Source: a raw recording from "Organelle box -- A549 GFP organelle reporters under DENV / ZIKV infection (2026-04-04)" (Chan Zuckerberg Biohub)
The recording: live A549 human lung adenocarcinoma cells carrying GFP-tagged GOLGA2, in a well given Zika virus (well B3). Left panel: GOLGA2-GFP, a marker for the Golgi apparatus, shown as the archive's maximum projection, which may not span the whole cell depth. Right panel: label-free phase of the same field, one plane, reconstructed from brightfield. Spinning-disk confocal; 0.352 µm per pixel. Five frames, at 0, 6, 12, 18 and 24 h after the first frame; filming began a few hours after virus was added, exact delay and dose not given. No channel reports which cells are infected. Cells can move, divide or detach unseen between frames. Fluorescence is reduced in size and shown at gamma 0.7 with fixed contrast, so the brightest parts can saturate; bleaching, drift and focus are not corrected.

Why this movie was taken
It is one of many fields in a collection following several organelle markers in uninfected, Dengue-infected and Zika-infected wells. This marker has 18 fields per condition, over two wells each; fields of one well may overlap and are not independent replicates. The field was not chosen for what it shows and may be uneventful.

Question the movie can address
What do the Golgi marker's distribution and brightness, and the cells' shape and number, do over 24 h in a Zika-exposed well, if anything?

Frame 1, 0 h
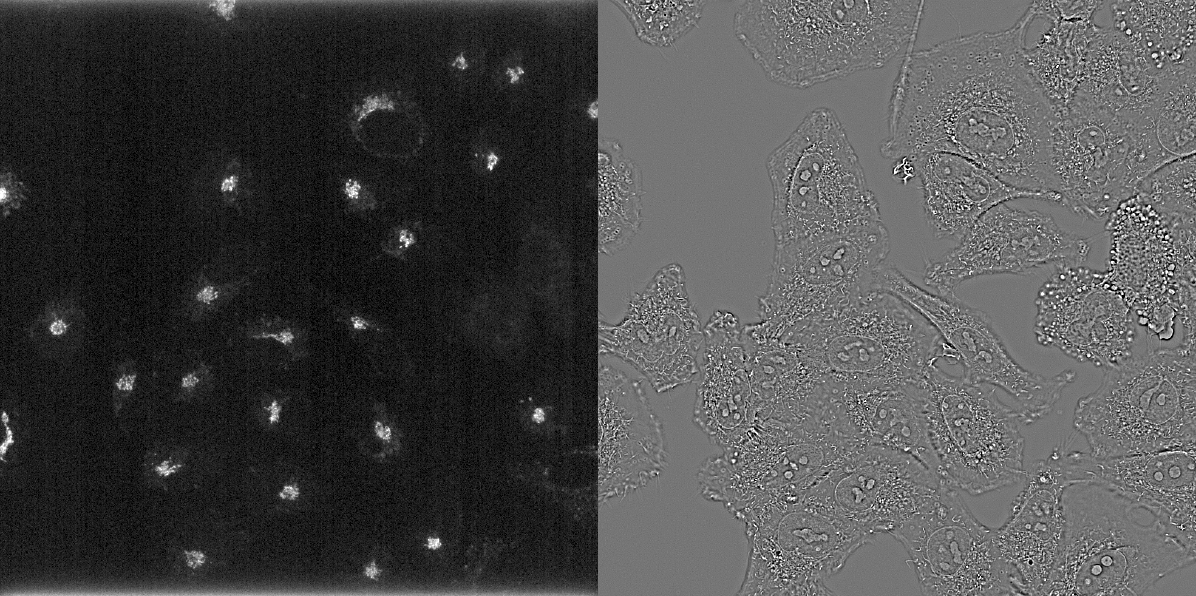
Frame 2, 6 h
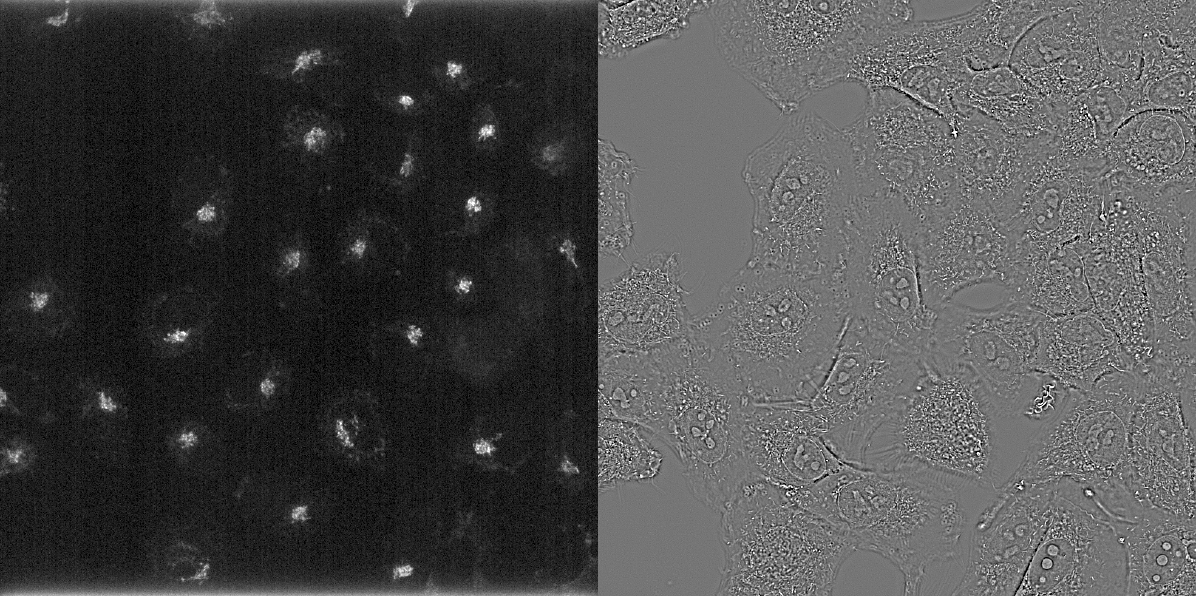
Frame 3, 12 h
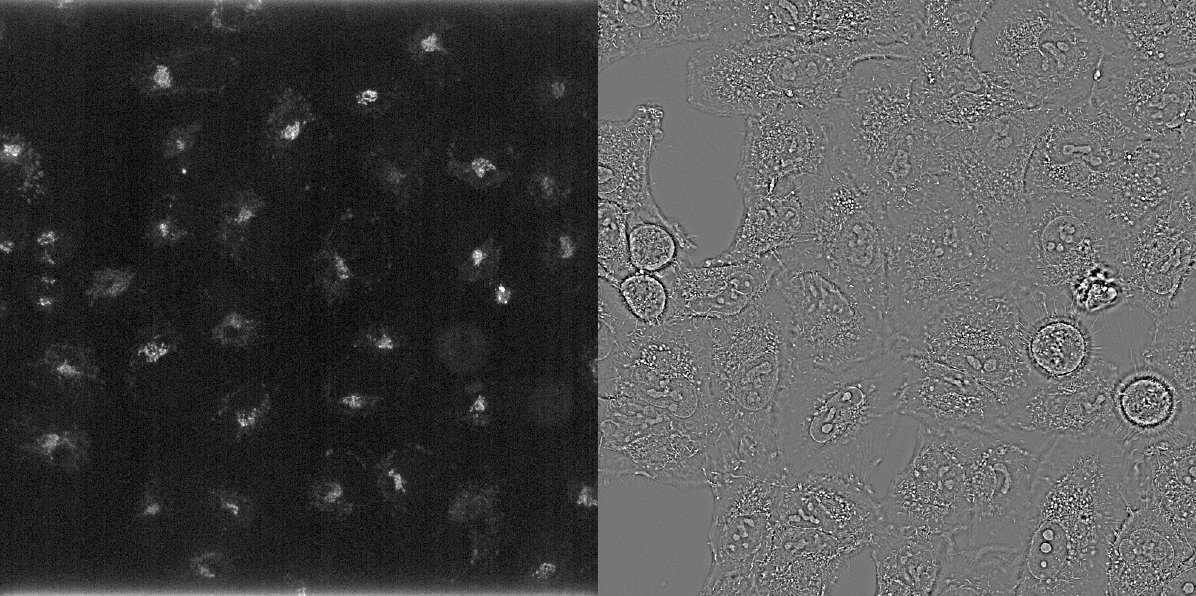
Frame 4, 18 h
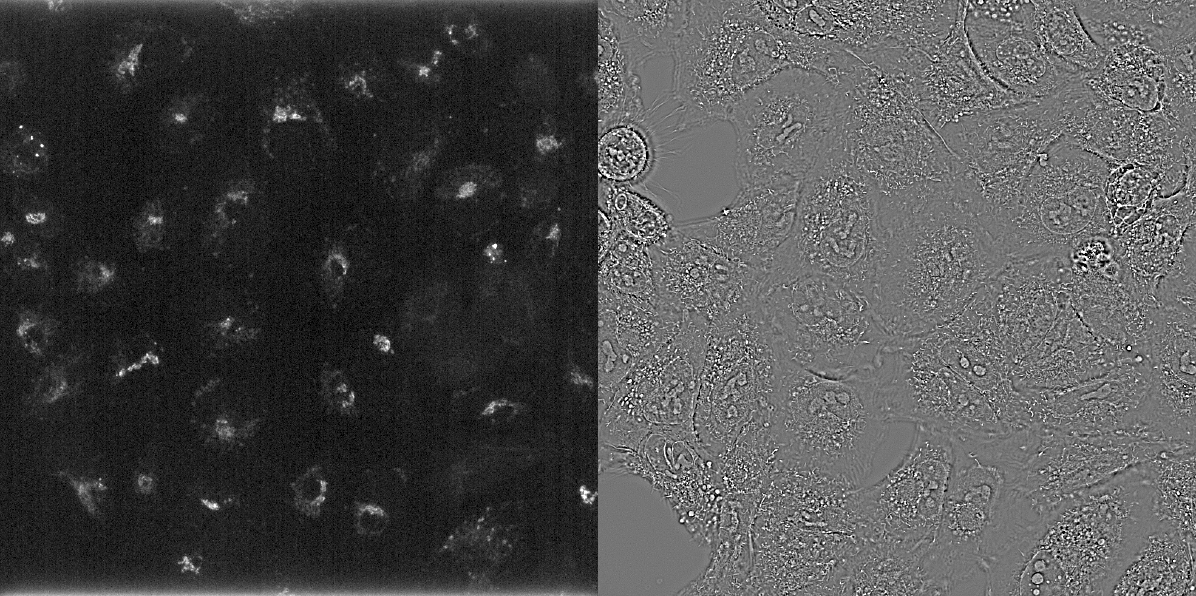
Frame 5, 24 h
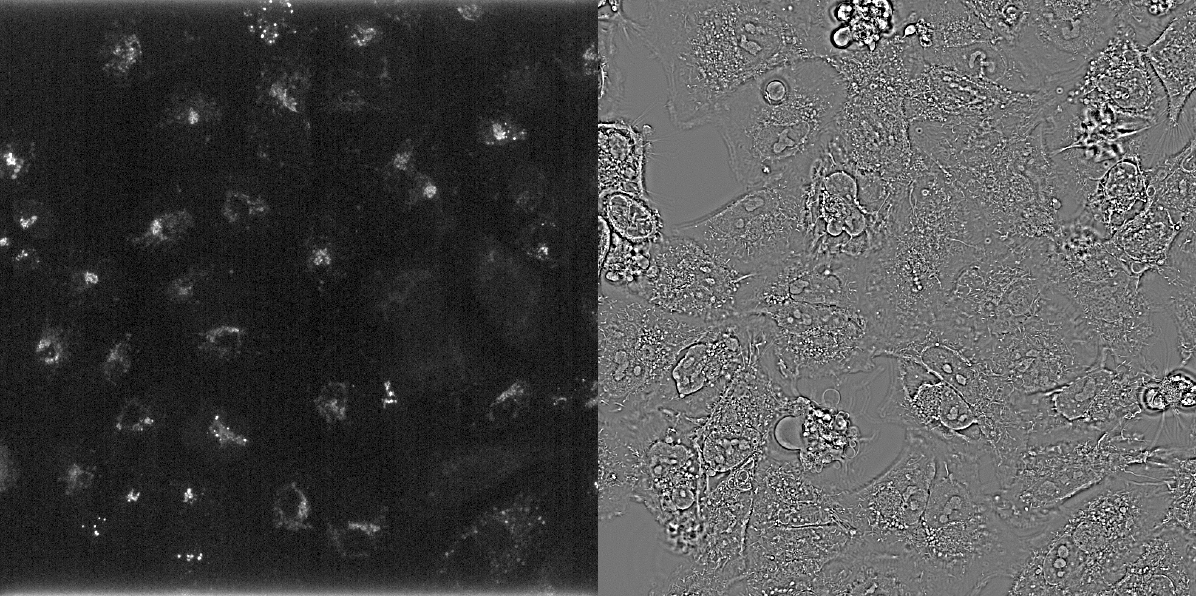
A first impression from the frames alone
Most Golgi loosen and dim within one 6 h interval, well before widespread blebbing. Seen: bright compact clusters fall from 20 of 24 at 6 h to 10 of 34 at 12 h (counts from the notes), while the cells stay flat with clear nuclei; widespread blebbing appears only at 24 h. Inference: cis-Golgi change precedes visible damage and is too early and too widespread to be only a consequence of death. Many cells changing in the same interval fits a single round of infection or a shared well-level signal such as a secreted factor or medium stress. Sharp clusters in the same frame argue against defocus as the whole explanation.

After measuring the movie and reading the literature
Golgi gradually loosens in Zika-exposed lung cells
In lung cancer cells given Zika virus, the tight Golgi cluster beside the nucleus loosens in a growing share of cells over the first 18 hours of filming, before most cells look damaged, but not in one sudden step, and much of the dimming also appears in a virus-free field.

What could not be shown comes first. Whether a loosened Golgi belongs to an infected cell, and whether it loosens before that same cell is damaged, is untested: there is no infection channel and cells cannot be followed safely across 6 h gaps. The claimed single step between 6 and 12 h was tested and came out against.

In healthy A549 cells the Golgi is a compact ribbon beside the nucleus. In this Zika-exposed field the share of loose Golgi (under 60% of signal within about 3 µm of the brightest point) rises 2/20, 5/24, 10/30, 18/30, 18/32 over the five frames. So the change is real, but it is a minority at 12 h and continues to 18 h; a line fits concentration as well as a step. Two other Zika fields, one in the same well, change mainly at 0-6 h. Only peak brightness in this field prefers a 12 h step. This speaks against one well-wide trigger and fits asynchronous onset, an inference.

The association with Zika wells holds in what I counted. Loose Golgi in three fields from two wells go from 4/47 to 38/68 at 18 h, against 5/41 to 2/58 in two uninfected fields. Leaving out the discovery movie, the 18 h contrast is still -0.23 [-0.32, -0.13]. One uninfected field starts loose and tightens, inflating this; against the other alone the contrast for all three Zika fields is -0.18 [-0.24, -0.11]. Cells, not wells, were resampled. One Dengue field loosens less clearly. Two Zika fields partly recover by 24 h.

Dimming is largely not specific: uninfected B4 dims similarly (peak 60 to 45) as its Golgi number rises, without loosening. Total GFP in the field does not fall, but a maximum projection is not a sum, so loss of protein is not excluded.

Blur does not reproduce the loosening, nor does saturation. The projection could alter apparent spread if cell height changes; without z-stacks this stays open, though all conditions were projected alike. Flat cells dominate at 12 h, with a few rounded cells and one blebbed remnant; widespread damage appears by eye at 24 h.

No paper accompanies the data. The nearest known result, PMC8648732, shows dispersed GM130 in Zika- and Dengue-infected cells at 48 h, with NS1 sufficient; PMC13517270 and PMC8699624 show Golgi rearranged around the Zika replication compartment by 24 h. PMC13288479 shows microtubule changes in Zika-infected A549 cells by 16 h, a possible but untested mechanism. What is left is a coarse live time course in A549: a known effect in a further setting.

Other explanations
1. Synchronous one-interval step from a single infection round or a well-level signal: about 10%. For: peak brightness here fits a 12 h step better than a line. Against: loose share keeps rising to 18/30 at 18 h; the other two Zika fields, one in the same well, change mainly at 0-6 h.
2. Defocus: under 5% as the whole cause. Fine texture does not fall and blur does not widen clusters.
3. Maximum projection: cannot by itself explain a difference between conditions, but a cell whose height changes could look tighter or looser, and rounded cells may lie outside it. No z-stack to test; under 10%.
4. Division and density: main contributor to the fall in brightness per Golgi (B4 dims likewise), under 10% for loosening (B4 and B1 do not loosen). Mitotic fragments affect few cells.
5. Consequence of dying: about 10% for the early part; few blebbed cells at 12 h. More likely for scattered puncta at 24 h. Needs single-cell tracking, not possible at 6 h spacing.
6. Well or seeding difference unrelated to virus: about 15%; two wells per condition only.
7. Bleaching: may lower peaks, cannot redistribute signal.
8. Secreted factor on bystanders: not separable without an infection marker, UV-inactivated virus or filtered medium.

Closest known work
NEAREST: PMC8648732 (opened, passages read). GM130 (the GOLGA2 protein) goes from dots near the nucleus to a fuzzy, dispersed pattern in Zika- and Dengue-infected Vero, BHK-21 and C6/36 cells at 48 h, MOI 3; NS1 expression alone does this; GOLGA2 mRNA rises at 24 h in BHK-21. Same: protein, both viruses, loosening. Differs: fixed cells, one imaging time, other cell lines. Left as new: a coarse live time course in A549 only.
PMC13517270 (opened, passages read): compact GM130-stained Golgi of SNB-19 cells becomes more dispersed on or in the Zika replication compartment; 24 h, fixed.
PMC8699624 (opened, passages read): GM130 around and at the core of the Zika viroplasm at 24 h; microtubule link; fixed SNB-19.
PMC13288479 (opened, passages read): in A549, Zika replication vesicles cluster asymmetrically by 24 h and microtubule acetylation rises by 16 h; returned passages did not describe the Golgi.
PMC8435300 (opened, passages read): Golgi barely visible by electron microscopy in Zika-infected glioblastoma cells.
PMC10766649 (opened, passages read): flavivirus and cytoskeleton; no Golgi passage returned.
PMC11627363 (abstract only): avian influenza fragments the A549 Golgi.

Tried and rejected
Rejected: defocus; saturation; flux differences; a step at 12 h as better than a line for concentration; choice of threshold or disc radius as the source. Not usable: conserved field total as proof that no GOLGA2 is lost, because a maximum projection is not a sum and cell number rises; phase sharpness, which falls in an uninfected field too. Could not be run: single-cell onset times, infection status, z-depth, well-level statistics. A folder named other4, present but not opened by me, was measured by script in earlier calls; its identity could not be verified, so it is not counted.

